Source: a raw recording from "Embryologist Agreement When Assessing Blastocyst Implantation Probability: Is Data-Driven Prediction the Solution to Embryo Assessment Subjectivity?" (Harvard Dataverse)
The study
Embryologists and a computer model graded videos of human IVF embryos for implantation probability, and three embryologists also gave morphology scores. The collection supports a comparison of these assessments. There are no treatment or control groups. This embryo's grades and outcome are not given.

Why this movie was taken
It is one recording of many, not chosen for what it shows. It films one living human embryo in a round microwell of a time-lapse incubator (EmbryoScope-type, inferred). Grey is label-free transmitted light at one focal plane, so parts out of focus may be missed; there are no fluorescent markers. The large ring is the well wall. There are 471 frames, about 15 min apart and slightly uneven, from 0.4 h to 118.0 h on the instrument's clock (zero inferred to be insemination). Frame 100 = 25.2 h, 200 = 50.2 h, 300 = 75.2 h, 400 = 100.2 h. Pixel size, insemination method and culture conditions are unknown; no treatment is recorded. The video was compressed, shrunk to 360 px, given one fixed contrast and not registered; corner labels are blanked. Abrupt whole-field changes in position, focus or brightness are probably from the instrument or dish handling.

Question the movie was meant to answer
How does this embryo's appearance change during culture, when do any changes occur, and what could an assessor grade from them?

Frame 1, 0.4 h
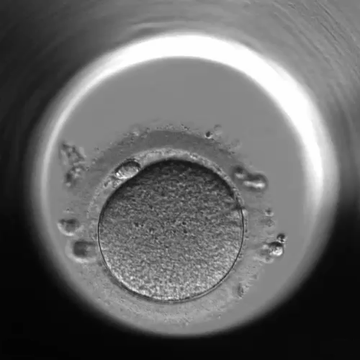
This is a human egg at the very start of development, a single cell still completing meiosis or only just released from its arrest. Its evenly granular cytoplasm shows no pronuclei and no cleavage furrow. One small body lies in the perivitelline space, the gap between egg and zona pellucida; it is most likely the first polar body, which would mean the egg had reached metaphase II. The thick glycoprotein zona surrounds both, and the few rounded cells stuck outside it are probably leftover cumulus cells. So clean an egg at 0.4 h, with a faint crease in the cortex about a quarter turn from the polar body, would fit recent sperm injection, but the method is not recorded and fertilization cannot be seen yet.

In other human embryos, sperm-triggered calcium oscillations restart meiosis, a second polar body is extruded within a few hours, and two pronuclei form and later break down before first cleavage at roughly a day. Maternal stores drive the early divisions until the embryonic genome takes over around the four- to eight-cell stage; compaction and a fluid-filled blastocyst follow by about day five. The recording tests whether and when this embryo passes those steps, and how evenly it divides, which is what assessors grade.

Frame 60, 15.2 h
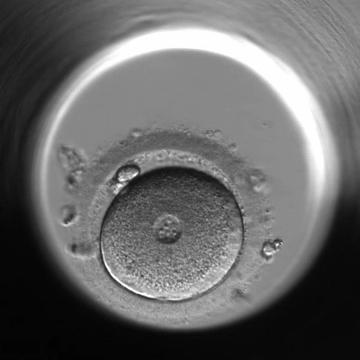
The egg has resumed and probably finished meiosis, and has become a pronuclear-stage cell. From about 4 to 5 h a smaller bright body becomes clear beside the first polar body, probably the second polar body. The egg's diameter shrinks by about 4% by 9 h, widening the perivitelline space, and the cortical crease has faded.

A pronucleus is faint at 7.4–7.9 h on the polar-body side, distinct by 10.2 h, then enlarges and moves to the centre, where it stops at about 14 h. Starting near the polar bodies suggests maternal chromatin, probably carried by dynein along microtubules as its envelope imports protein and swells. Several nucleolus precursor bodies are visible inside. The paler cell margin fits organelles being drawn inward.

Only one pronucleus is resolved. A second may lie above or below it, but a single-pronucleus egg, for example from activation without a sperm contribution, remains possible, so normal fertilization is unproven.

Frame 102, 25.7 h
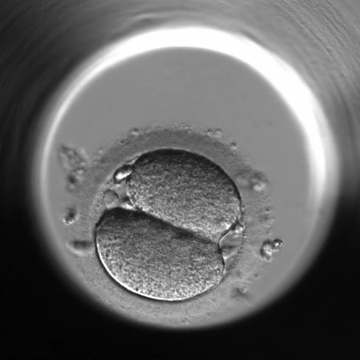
The egg has left its pronuclear stage, completed its first mitosis and become a two-cell embryo. From about 16.6 h a second pronucleus emerges from behind the first, and by 20.4 h the two overlap side by side, with nucleolus precursor bodies crowded toward their interface. Two pronuclei make normal fertilization likely, though parental origin cannot be seen. In human zygotes, chromatin also gathers there, which probably helps the spindle capture both genomes.

Both pronuclei are still present at 22.2 h, fade at 22.4 h and are gone by 22.7 h, consistent with CDK1-driven envelope breakdown. The pale cortex disappears as granules spread back outward, and the cytoplasm coarsens. A furrow starts on the polar-body side at 25.2 h, and by 25.7 h an actomyosin ring has presumably cut the cell, with the cleavage plane running from near the polar bodies to the opposite side.

The two blastomeres look nearly equal, and no nuclei are resolved yet. Small clear bodies at both furrow ends are probably minor fragments or blebs, although one may be a displaced polar body. An assessor could score timing, evenness and low fragmentation.

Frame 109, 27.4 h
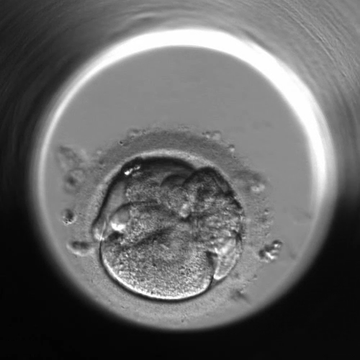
The embryo is losing its tidy two-cell form through vigorous cortical deformation and irregular, possibly multipolar cleavage. From 25.9 to 26.4 h small blebs gather at the furrow end away from the polar bodies, while the lower blastomere briefly shows a granule-poor cortical rim. By 26.9 h the cells have reshaped abruptly: new clefts cross the upper half, and the old boundary is hard to follow centrally. By 27.4 h several unequal lobes and clear, organelle-poor bodies surround one large, smoother blastomere.

In other human embryos a second cell cycle takes roughly 10 to 12 h, so these clefts are too early for normal replication and division. A multipolar first spindle, or unstable cytokinesis with actomyosin-driven blebbing and partial furrow regression, could explain them. I cannot tell cells from anucleate fragments because no nuclei are resolved, and some lobes may be reabsorbed.

My earlier reading of even cleavage with low fragmentation was premature; an assessor would now note possible direct cleavage and marked fragmentation.

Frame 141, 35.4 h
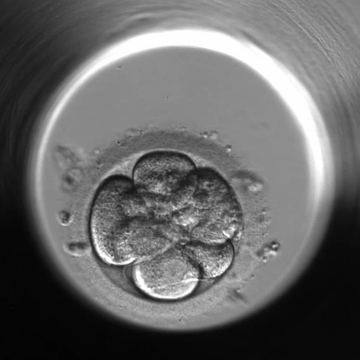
The embryo has calmed its cortex, passed through several quiet hours and then divided again. Between 27.4 and 30.2 h the clear blebs retract or merge and the lobes round up; by 32.7 h the right-hand lobes look like one cell-sized mass. This fits actomyosin tension relaxing and membrane reattaching to the cortex, so my earlier "marked fragmentation" was partly transient blebbing.

From 31.4 to 34.2 h the large blastomere, another overlapping it, and smaller cells above and beside them keep their arrangement, probably through interphase and DNA replication, though I resolve no nuclei.

Between 34.2 and 35.4 h the large smooth profiles give way to at least five or six rounded, granular, unequal profiles. About 9 to 10 h after first cleavage, this fits a second mitotic round in the larger cells. Having more than four profiles supports an extra-daughter first cleavage, but some may be anucleate fragments. An assessor would note uneven cells and abnormal cleavage.

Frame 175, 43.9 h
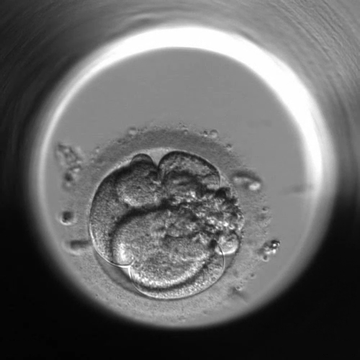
The embryo finishes its second turbulent cleavage episode, then settles into a quiet state with a persistent fragment cluster. Between 35.4 and 38.2 h the cells repeatedly reshape: the two rounded profiles opposite the polar-body side give way to one broad, flattened cell, while the right-hand mass breaks into small blebs. By 39.7 h about four large, unequal blastomere profiles remain, with smaller bodies between and beside them.

The later hours bring mainly slow spreading and closer overlap of the large cells, as expected when cortical tension falls after mitosis, probably in interphase. Nuclei remain unresolved, and this is not evidence of compaction.

My count of five or six cells at 35.4 h probably included transient lobes; partial furrow regression or cell fusion could also have reduced it, as could overlap out of focus. Unlike the earlier blebs, these persist for over four hours, so many have probably pinched off as fragments, removing cytoplasm from the blastomeres. An assessor would mark down unevenness and localized fragmentation.

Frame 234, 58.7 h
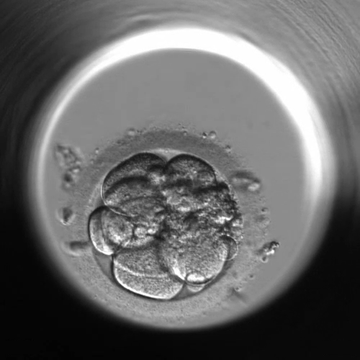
The embryo passes through a third round of divisions, cell by cell, then enters a quieter phase at roughly seven to nine cell-sized profiles. The four large blastomeres keep their arrangement until about 46.7 h. The broad cell on the polar-body side furrows first and has split by 47.7 h; the large central cell overlapping it cleaves next, at 47.9–48.2 h. The cell along the opposite edge is still whole at 48.9 h and remodels only at 49.9–50.4 h, with rounded lobes and clear blebs appearing in its place. By 51.4 h smaller, rounded daughters ring the embryo. Coming about 12 to 15 h after the previous round, this fits a full cycle of DNA replication and mitosis, and suggests those large profiles were true nucleated cells on slightly different clocks.

The last of these, beside the fragments, is still lobed at 51.4 h but is a single large, smooth profile by 53.7 h. Its furrow may have regressed, leaving it binucleate, though overlapping cells could look the same.

From 53.7 h the cells mostly hold position, probably in interphase. The fragment cluster persists without organizing into cells, supporting anucleate debris. In other human embryos the embryonic genome takes over around this stage, but that is invisible here. Borders remain distinct, so there is no compaction; an assessor would note on-time cell number but unevenness and fragmentation.

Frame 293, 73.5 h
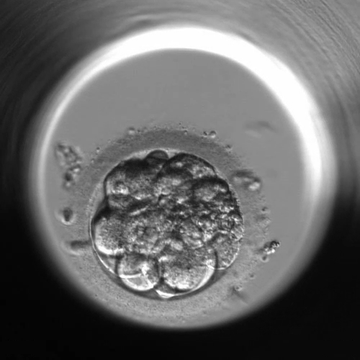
The embryo holds still, then goes through a fourth, staggered round of cleavage that divides its cytoplasm into roughly ten to fourteen cell-sized profiles, overlap making the count uncertain. Until 63.7 h the large cells mostly keep their places and slowly slide over each other, probably in a long interphase. The exception is the large cell beside the fragments, which shows clear rounded blebs from about 59 to 62 h and a protruding clear bleb from 62.7 to 64.2 h, so its cortex stays unstable. The broad smooth cell opposite the polar-body side draws in from 64.4 h and by 65.7 h has given way to several smaller rounded profiles, while a large cell on the polar-body side stays intact; that one breaks into smaller lobes at 66.4–66.7 h. This lag fits blastomeres running independent cell cycles, about 16 to 17 h after the third round.

From 68.5 h rearrangement slows. One cell near the centre shows a round inner outline at 71.0 h, possibly a nucleus. The outer margin remains scalloped, so E-cadherin-driven compaction, which often begins around now in human embryos, is not yet evident, although central borders are harder to trace. The fragment cluster persists. An assessor would credit continued division but still note unevenness and fragmentation.

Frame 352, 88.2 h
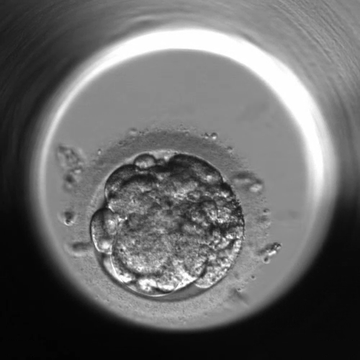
The embryo moves from loosely packed blastomeres to a partially compacted morula. At 76.0 h its cells are still rounded with a scalloped margin. By 78.5 h central borders blur and the margin on the side opposite the fragments is drawn into a peak. By 81.0 h the central cells have flattened together, and by 88.2 h most form one broad, granular mass.

In human embryos, actomyosin tension at the outer cell surface drives this step while E-cadherin anchors the contacts. The same machinery probably acts here, preparing for polarity and trophectoderm formation. Overlap may hide some borders.

Compaction is incomplete and unstable. Between 81.0 and 85.7 h peripheral profiles change shape and clear round bodies appear, so some divisions or blebbing may continue. At 88.2 h at least two profiles and the fragment cluster remain outside the mass. Other human studies link exclusion to abnormal cleavage, which would fit this embryo's early history. No cavity is visible; an assessor would grade partial compaction.

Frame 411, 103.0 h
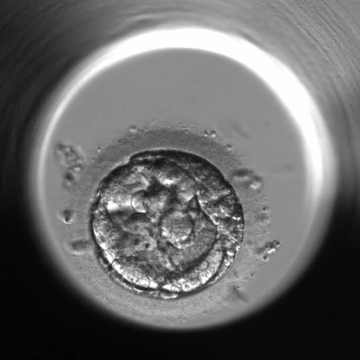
The embryo turns from a partly compacted morula into an early cavitating blastocyst. The central mass stays broad and granular to 93.2 h, when a cleft opens on the side opposite the fragments. By 95.5 h smaller rounded cells with sharp borders replace much of it, and outer cells still round up and shift at about 97–98 h. This fits another mitotic round with temporary loosening of contacts, though decompaction alone could look similar.

A small, smooth, clear pocket appears among cells opposite the fragments by 98.7–99.2 h, beneath an outer edge that has become smoother, and is obvious by 99.7 h. By 103.0 h the clear spaces are broader, curved cell edges border them, and the embryo nearly fills the zona. In mammalian embryos, outer cells seal with tight junctions and pump sodium inward, and water follows; this probably drives the swelling here. Vacuoles could mimic small pockets, but wider spaces plus an embryo-wide change favour a blastocoel.

The fragment cluster remains pressed against the zona, outside the cavitating mass. A rounded cell lies centrally, but no inner cell mass can be assigned. An assessor could note cavitation beginning around 99 h, without clear zona thinning.

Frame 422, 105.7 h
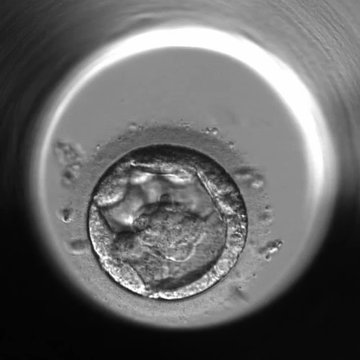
The embryo is expanding its blastocoel and organizing its cells into an outer layer and a candidate inner cell mass. By 103.5 h the rounded central cell no longer stands apart and a broad granular mass with a lobed border has formed. Clear space then widens beside it, mainly from 104.5 h. The separate pockets now read as one larger cavity, which weakens the vacuole explanation.

Outer cells become a more continuous rim, with straight, taut inner edges by 105.7 h, and the notch in the embryo's margin is gone by 104.5 h. The embryo's diameter grows by roughly 5%, which fits fluid pressure stretching a sealing trophectoderm against the zona. One rim cell bulges into the cavity as a rounded profile at 104.5 h, then flattens; mitotic rounding is possible, but I see no division.

The central mass could partly be trophectoderm seen face-on. The fragment cluster is harder to separate from the rim, perhaps pressed flat. An assessor could now call this a blastocyst, with no obvious zona thinning and inner-cell-mass grading still provisional.

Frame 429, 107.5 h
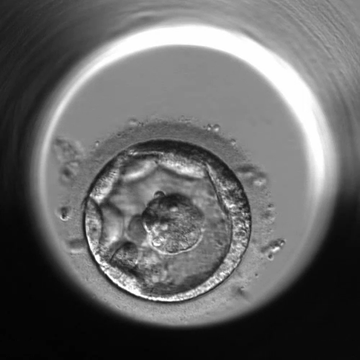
The embryo is separating its inner cell mass from the stretching trophectoderm while the blastocoel keeps expanding. The broad central mass loses its thin extension toward the rim on the fragments' former side between 106.2 and 106.5 h. Its thicker bridge to the opposite wall narrows until 107.0 h and parts by 107.2 h, leaving a compact, rounded, granular cluster with a sharp border. Cell-cell adhesion and cortical tension probably round it up as fluid pressure pulls the wall away, though cell sorting may contribute.

The embryo widens by roughly another 4–5%, and several outer cells now bow smoothly into the cavity between their junctions. At the parted bridge, one or two rounded cells remain near the wall; they could be trophectoderm, unsorted inner cells or excluded cells, and I see no clear division.

The cluster looks free-floating, but it is probably anchored to trophectoderm above or below focus. This strengthens the inner-cell-mass assignment: part of the earlier broad mass was probably wall cells seen face-on or bridging cells. An assessor could now grade it as compact, with cell number uncertain.

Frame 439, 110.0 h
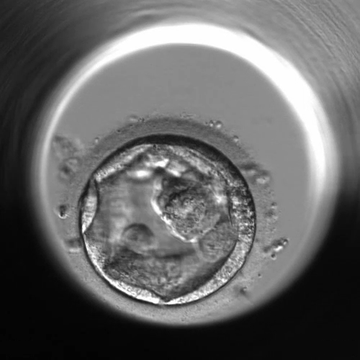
The embryo's inner cell mass comes to lie against the trophectoderm wall in this view while the blastocoel keeps expanding. The cluster shifts quickly away from the centre by 108.0 h, overlaps the nearby wall by 108.2 h, then slides along it. Around 109.2–109.5 h the taut wall edge there breaks into smaller lobes, and by 110.0 h the cluster lies obliquely, with a straighter cavity-facing edge and a granular neighbouring cell newly in view. It was probably attached out of focus before and has been carried sideways as the wall stretched. Rotation could contribute, but the rounded profile across the cavity barely moves after 108.0 h. Overlap in one focal plane does not show new adhesion, so the polar trophectoderm, the wall that truly holds the inner cells, cannot be placed here.

The embryo widens by about another 6%, consistent with continued fluid pumping. Near the former bridge, a dark, angular cell flattens into the wall by 109.2 h, favouring trophectoderm; the rounded profile's identity remains uncertain. An assessor could note further expansion and a sizeable inner cell mass, whose apparent compactness now depends partly on viewing angle.

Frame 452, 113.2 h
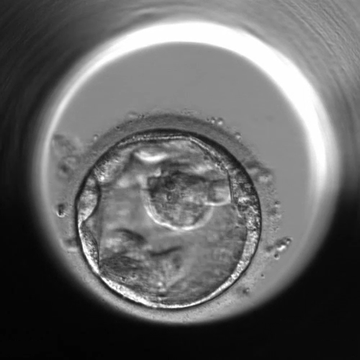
The embryo keeps filling its blastocoel, and the trophectoderm is stretching into a thinner, smoother epithelium. The embryo widens by roughly another 5%. The peaked cell junction opposite the inner cell mass flattens away between 111.5 and 112.2 h, and the neighbouring wall becomes a slim, even rim. Attached debris outside the zona moves outward less than its inner edge does, suggesting that the zona is beginning to thin.

The inner cell mass rounds up by 110.5 h, then after 111.5 h draws back from the side wall. By 113.2 h a pale, smooth, cell-sized link spans that gap. It is probably a trophectoderm cell or process still adhering as the wall recedes, though I cannot resolve its junctions. The main attachment is probably elsewhere, partly out of focus.

The granular neighbour fades by 111.5 h, fitting flattening or focus loss. An assessor could grade a distinct, compact inner cell mass and progressing expansion, without visible hatching.

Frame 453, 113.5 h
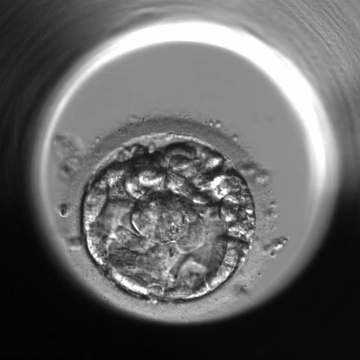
The blastocyst has partly collapsed: within about 15 minutes it loses blastocoel fluid, and its stretched trophectoderm recoils. The embryo narrows by roughly 6–7%. The wall nearest the inner cell mass pulls away from the zona, leaving a clear gap, while its thin rim becomes thick, crowded, rounded cells. Debris stuck to the zona moves inward from both sides, so the zona had been elastically stretched, which supports my thinning interpretation.

The speed favours leakage over slower pumping. Tight junctions probably opened briefly under pressure; in mouse blastocysts this can happen when a trophectoderm cell rounds for mitosis, but I see neither a division nor the leak site. Actomyosin contraction probably helps the cells shorten.

The inner cell mass moves inward with the wall and stays coherent, although overlapping cells blur its border; the pale link is no longer distinct. Some cavity remains. An assessor should record a partial collapse, not necessarily degeneration; resealing and re-expansion would show viability.

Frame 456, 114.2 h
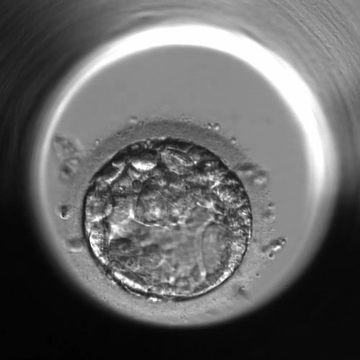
The blastocyst is settling after its partial collapse: the pulled-in trophectoderm spreads back against the zona, but net re-expansion is not yet clear. The gap beside the inner cell mass narrows through 113.7 h and has largely closed by 114.0 h. Meanwhile the zona's inner diameter shrinks by another 3% or so, so elastic recoil helps close the gap. The embryo's own visible area changes little, suggesting that it is mainly rounding into a smaller shell. Leakage has probably slowed or stopped; resealing and renewed pumping are possible but unproven.

The inner cell mass follows the wall outward, mainly after 113.7 h, and changes from a distinct ball to a broader mass under crowded trophectoderm. Overlap and focus contribute to its blurred upper border. Opposite it, the open cavity looks clearer. Across from the mass, an angular fold gives way by 113.7 h to a persistent curved edge, probably a trophectoderm cell border relaxing as tension redistributes. An assessor should delay grading until the blastocyst re-expands.

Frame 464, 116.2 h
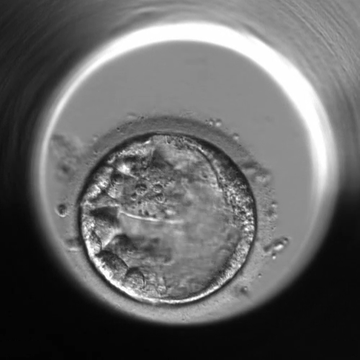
The blastocyst has resealed and is refilling, so the fluid loss was a recoverable collapse. Its width stays at a minimum until about 114.7 h, then climbs; by 116.2 h it is roughly 6% wider, regaining a little over half of the lost diameter. Debris on the zona mostly moves outward less than the inner edge, consistent with the shell being stretched thin again. Renewed ion pumping with water following is the likely driver.

The trophectoderm reopens unevenly. Between 114.5 and 115.0 h crowded cells beside the inner cell mass on the cavity side flatten into a smooth granular rim, and the curved border across the cavity disappears, fitting a relaxing fold. A strand joining the mass to that wall fades by 115.2 h, having detached or left focus. Opposite, several rounded cells remain along the wall, perhaps unspread trophectoderm or excluded cells.

The inner cell mass now lies as a flatter, broader granular sheet with a straight cavity edge. Several round inclusions become clear in that region from 114.7–115.2 h; vacuoles, apoptotic bodies or nuclei are possible. An assessor could resume grading expansion, but should grade inner-cell-mass compactness cautiously.

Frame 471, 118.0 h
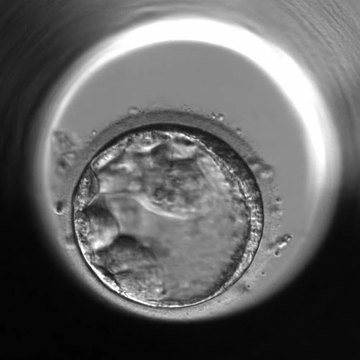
The blastocyst overshoots its recovery and becomes a more expanded blastocyst: it widens steadily by about another 7%, returns to its pre-collapse width at roughly 117.0–117.5 h and ends 2–3% wider. That implies roughly a fifth more volume in under two hours if it is near spherical, so the trophectoderm seal and ion pumping are probably working well. Zona debris again moves outward less than the inner edge, indicating further thinning without hatching.

Rising tension flattens wall cells near the inner cell mass into thin, lens-shaped profiles by 117.7 h. The rounded cells farther along merge visually into a broad granular patch after 117.0 h, favouring spreading trophectoderm, though focus contributes. One neighbour instead bows smoothly into the cavity.

The inner cell mass changes from a flat sheet to a rounded bulge from 117.0 h, leaving a tapered strand to the side wall; strings between inner cell mass and wall are common in human blastocysts (PMC9366165). Its inclusions blur, their identity unresolved. An assessor could finally grade an expanded blastocyst with a sizeable inner cell mass, alongside its abnormal early cleavage and recovered collapse; implantation remains unknown.

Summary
A human embryo runs early divisions largely on maternal stores, then makes an epithelium that pumps fluid inward around an inner cell mass. This egg had one probable polar body at 0.4 h, a second by about 4–5 h, and two visible pronuclei from about 16.6 h until they broke down at 22.4–22.7 h. It was two-celled at 25.7 h, but by 27.4 h irregular cleavage and blebbing had produced unequal lobes, partly reabsorbed later. Further divisions came around 34–38, 47–50 and 64–67 h, leaving a persistent fragment cluster. The cells partly compacted between 78.5 and 88.2 h, loosened by 95.5 h, and a cavity opened from about 99 h. An inner cell mass was distinct by 107.2 h, as rising fluid pressure stretched the trophectoderm and zona. The blastocyst partly collapsed between 113.2 and 113.5 h, was narrowest, about 10% below its earlier width, at 114.2–114.7 h, and regained a little over half of that loss by 116.2 h. It returned to its old width at 117.0–117.5 h and ended 2–3% wider at 118.0 h. Ion pumping and junction sealing are inferred.

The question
The movie answers clearly how the appearance changes and when: pronuclei gone (22.7 h), two cells (25.7 h), disturbed cleavage (27.4 h), uneven cells (35.4 h), partial compaction (88.2 h), first cavity (about 99 h), distinct inner cell mass (107.2 h), partial collapse (113.5 h) and expanded blastocyst (118.0 h). It answers only partly what could be graded. Timing, unevenness, fragmentation, expansion and collapse are assessable, but the collapse would be scored differently by different rules: the embryo's estimated volume fell by roughly a quarter, short of the more than 50% some studies require (PMC6993169). Spontaneous collapse is associated with fewer euploid embryos and pregnancies (PMC10546075), which says nothing certain about this one. Exact cell counts, nucleation, inner-cell-mass cell number and trophectoderm continuity are limited by the single focal plane, and inner-cell-mass compactness changed with time and view. It cannot show implantation potential or compare assessors, because grades and outcome are absent.

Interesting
1. Disturbed first cleavage (25.9–27.4 h) did not prevent blastocyst formation. The embryo may have left abnormal material in the fragment cluster, which stayed outside the compacting mass. In other human embryos, cells from abnormal mitoses failed to join at compaction and stayed outside the blastocyst (PMC5575028). The disturbance is clear here; a multipolar spindle and correction by exclusion are guesses. Test: image DNA and microtubules live in donated research embryos, then sequence fragments, inner cells and trophectoderm separately.

2. The blastocyst lost fluid within about 15 minutes but took about three and a half hours to return to its earlier width, with no widening for the first hour or so. This could mean brief junction failure, resealing, then pumping. I am confident of the collapse and recovery, less so of the mechanism. Test: add a membrane-impermeant fluorescent tracer, image junctions, and inhibit the sodium pump during recovery.

3. Links joined the inner cell mass to the side wall at 113.2 h and, tapered, at 118.0 h. They could be adhesive tethers or signalling processes, as proposed for the strings seen in other human blastocysts (PMC9366165), or merely stretched cells. I am moderately sure they are cellular. Test: three-dimensional membrane imaging with lineage markers, then laser cutting to measure recoil.

